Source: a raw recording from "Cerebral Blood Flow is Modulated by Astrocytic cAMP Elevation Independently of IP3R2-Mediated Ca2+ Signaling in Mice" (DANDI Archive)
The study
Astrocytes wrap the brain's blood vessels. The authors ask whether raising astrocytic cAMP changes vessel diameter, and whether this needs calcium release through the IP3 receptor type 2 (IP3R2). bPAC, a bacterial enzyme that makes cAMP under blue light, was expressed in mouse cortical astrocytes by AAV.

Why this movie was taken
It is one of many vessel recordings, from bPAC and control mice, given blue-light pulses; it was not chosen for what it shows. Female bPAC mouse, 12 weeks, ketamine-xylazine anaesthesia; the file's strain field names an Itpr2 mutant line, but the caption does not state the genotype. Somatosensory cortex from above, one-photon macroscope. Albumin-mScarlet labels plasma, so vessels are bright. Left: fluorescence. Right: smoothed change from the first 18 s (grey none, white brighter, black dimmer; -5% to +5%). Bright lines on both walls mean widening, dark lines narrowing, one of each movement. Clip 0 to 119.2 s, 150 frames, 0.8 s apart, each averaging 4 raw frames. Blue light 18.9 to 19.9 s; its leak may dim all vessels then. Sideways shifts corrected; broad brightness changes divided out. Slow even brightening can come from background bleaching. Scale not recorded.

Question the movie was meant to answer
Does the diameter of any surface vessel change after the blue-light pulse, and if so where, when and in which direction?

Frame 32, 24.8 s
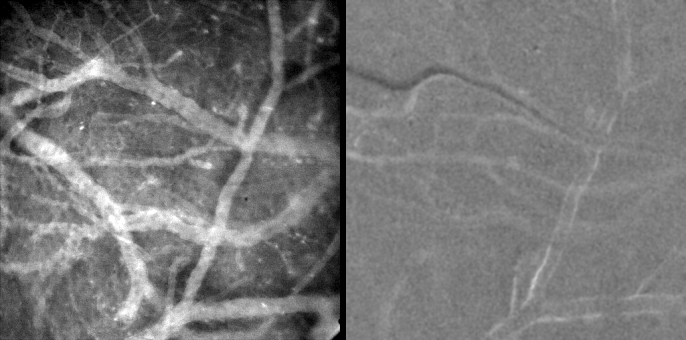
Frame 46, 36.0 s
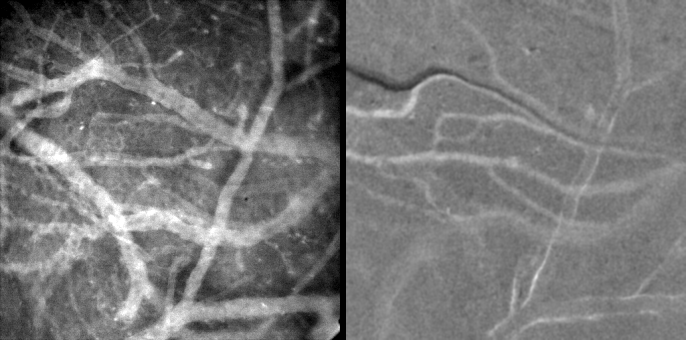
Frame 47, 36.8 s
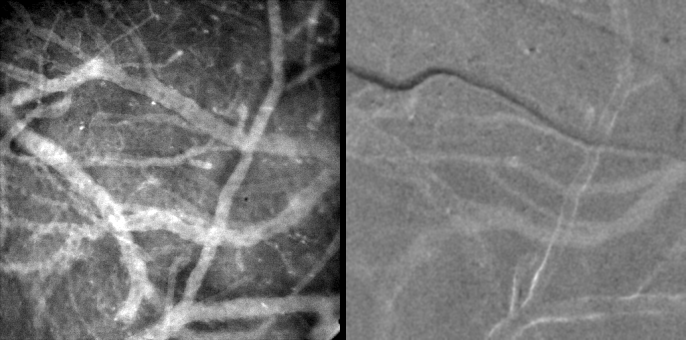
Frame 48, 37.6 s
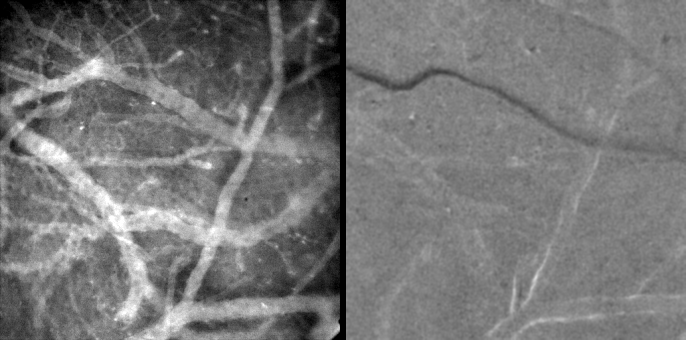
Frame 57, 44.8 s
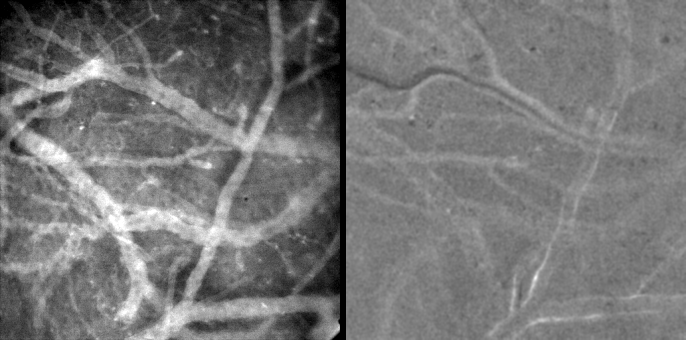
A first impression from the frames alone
One delayed, whole-length arterial dilation follows the light pulse. Frames: paired bright wall lines emerge at 23.2 to 24.8 s, 3 to 5 s after light off. They are strong along both walls by 30.4 s, still present at 50.4 s and largely gone by 54.4 s. The notes give a 7 to 11% peak against a resting flicker of about 2%. Later widenings of 2 to 4% are brief. Established: onset over seconds suits smooth muscle relaxation, and blue light alone can dilate surface arterioles. Inference: bPAC-driven astrocytic cAMP is a candidate cause, but one pulse without a control cannot establish it.

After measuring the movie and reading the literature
Brain artery widens briefly after blue light
After one second of blue light on a mouse cortex whose astrocytes carry a light-driven cAMP enzyme, a probable surface artery and the vessel joined to it widened by about a tenth within ten seconds and returned close to their starting width about 32 seconds after the light, in line with the general claim in the title of the source study, though this one movie cannot show the cause.

What cannot be tested comes first: there is no cAMP readout, one pulse in this field and one available control movie. The cause of the dilation is inference.

The observation itself holds. A straight vessel crossing the veins, probably a pial artery, widened after the pulse together with the larger vessel at its lower end and a narrow branch. Width left its resting range at 23.2 s, 3.3 s after light off, and peaked near 30 s at 8-13.5% along the artery and 9% in the joined vessel, against resting flicker of 1-1.7%. The mean was 5.9% at 34-51 s and 0.7% at 52-60 s. A second estimator agreed; shift, focus and saturation do not explain it. Averaging four raw frames cannot create it.

I then let an automatic ridge finder choose the segments. In this movie 21 of 37 widened by more than 2% at 24-51 s. All 12 that reversed lie on the artery and joined vessel. Seven vein or small-vessel segments widened without returning, which slow background change may explain; a true venous change is not excluded.

'One dilation' needs qualifying. Every segment dipped together at 32.8 s and recovered, and the end was a collapse within two frames. The tree then oscillated near 0.09 Hz, reaching 5% once. No later 27 s window averaged above 1.8%, compared with 6.4% here.

Repeats are mixed. Reversible widening appeared in 13/32 segments of one other bPAC mouse, but only 2/29 in the same mouse's other movie and 1/36 after a 3 s pulse; another mouse showed 8/29 sustained. The control had 0/20 reversible and 1/20 sustained. Against a purely bPAC reading, the control also rose early: 7/20 segments exceeded 1.5% at 21-23 s.

Smooth-muscle relaxation through astrocytic cAMP fits the delay and the control contrast. Light alone is the serious rival: blue light dilates surface arterioles in naive mice under ketamine-xylazine (PMC5290324). Conversely, a similar setup found no noticeable arteriole change with another astrocytic receptor (PMC10487464). I put cAMP as main cause at about 0.6.

The record's title already claims that astrocytic cAMP modulates cerebral blood flow independently of IP3R2 calcium, and this file's strain field names the Itpr2 mutant line, although its genotype is not stated. The movie appears to be an example of the study's general claim. The paper could not be found in the open library, so plots were not checked. The event is real and well measured, but ordinary for this dataset.

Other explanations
1. DIRECT PHOTODILATION without an opsin. For: PMC5290324 (passages read) reports blue light dilating surface arterioles, sparing veins, in naive mice, including under ketamine-xylazine, the anaesthetic here. The control shows an early rise, 1.8-2.8% by scaling in 3 of 4 hand segments and >1.5% in 7 of 20 automatic segments. Against: 0/20 control segments show the later reversible plateau; the control change is partly one-sided. Light dose is unrecorded and one control cannot exclude it. About 0.25 as main cause.
2. SPONTANEOUS vasomotion or a blood-pressure event that coincided with the pulse. For: synchronous 0.088 Hz oscillation, common fast dips at 33 and 52 s, only a 19 s baseline, only weak repeat in the same mouse. Against: 27 s window 6.4% versus at most 1.8% later; post-light widening in the other bPAC movies. About 0.13.
3. IMAGE ARTEFACT or processing. The clip averages 4 raw frames, corrects shifts and divides out broad brightness; averaging blurs fast pulsation but cannot make a 28 s two-wall widening confined to one tree. Against: shift <0.1 px, sharpness 0.7%, two estimators agree, no saturation, reversible. It may well explain the non-returning vein widths, since background bleaching is slow. About 0.02 for the artery.

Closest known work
Source paper (Vittani et al. 2024; not opened, title only): same experiment and general effect; details not compared.
Nearest paper opened: PMC5290324 (passages read): blue light alone dilates surface arterioles, not veins, in naive mice under ketamine-xylazine, with falling smooth-muscle calcium. Same: light-triggered arterial dilation. Differs: no bPAC; fibre light of known power.
PMC10487464 (passages read): same plasma label and thinned-skull macroscope; blue-light activation of a Gq receptor in astrocytes gave no noticeable arteriole change compared with C57BL/6. Differs: calcium-linked receptor, awake macroscope mice.
PMC4468581 (passages read): channelrhodopsin in astrocytes raised blood flow, onset about 0.7 s. Differs: ion channel and K+ route, flow not diameter, faster onset.
Left as new after these: nothing established; only the abrupt end and shared dips, untested.

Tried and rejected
Upper-left vein as a true dilation: by hand mostly one wall, 11-14%, non-returning; automatically 3-8% non-returning with both walls. Left unresolved, not claimed. Defocus or shift for the dip at 32.8 s: rejected. Control late rise of 5-8% in two hand segments: drift, mainly one-sided, non-returning. Noisy arc in the same mouse's other movie and the control's left branch: unusable. My hand-picked repeats ('4 of 4 widen') were biased towards responders; the automatic test narrowed this to reversible in 3 of 4, weak in two, plus one sustained. No propagation resolved at 0.8 s per frame.

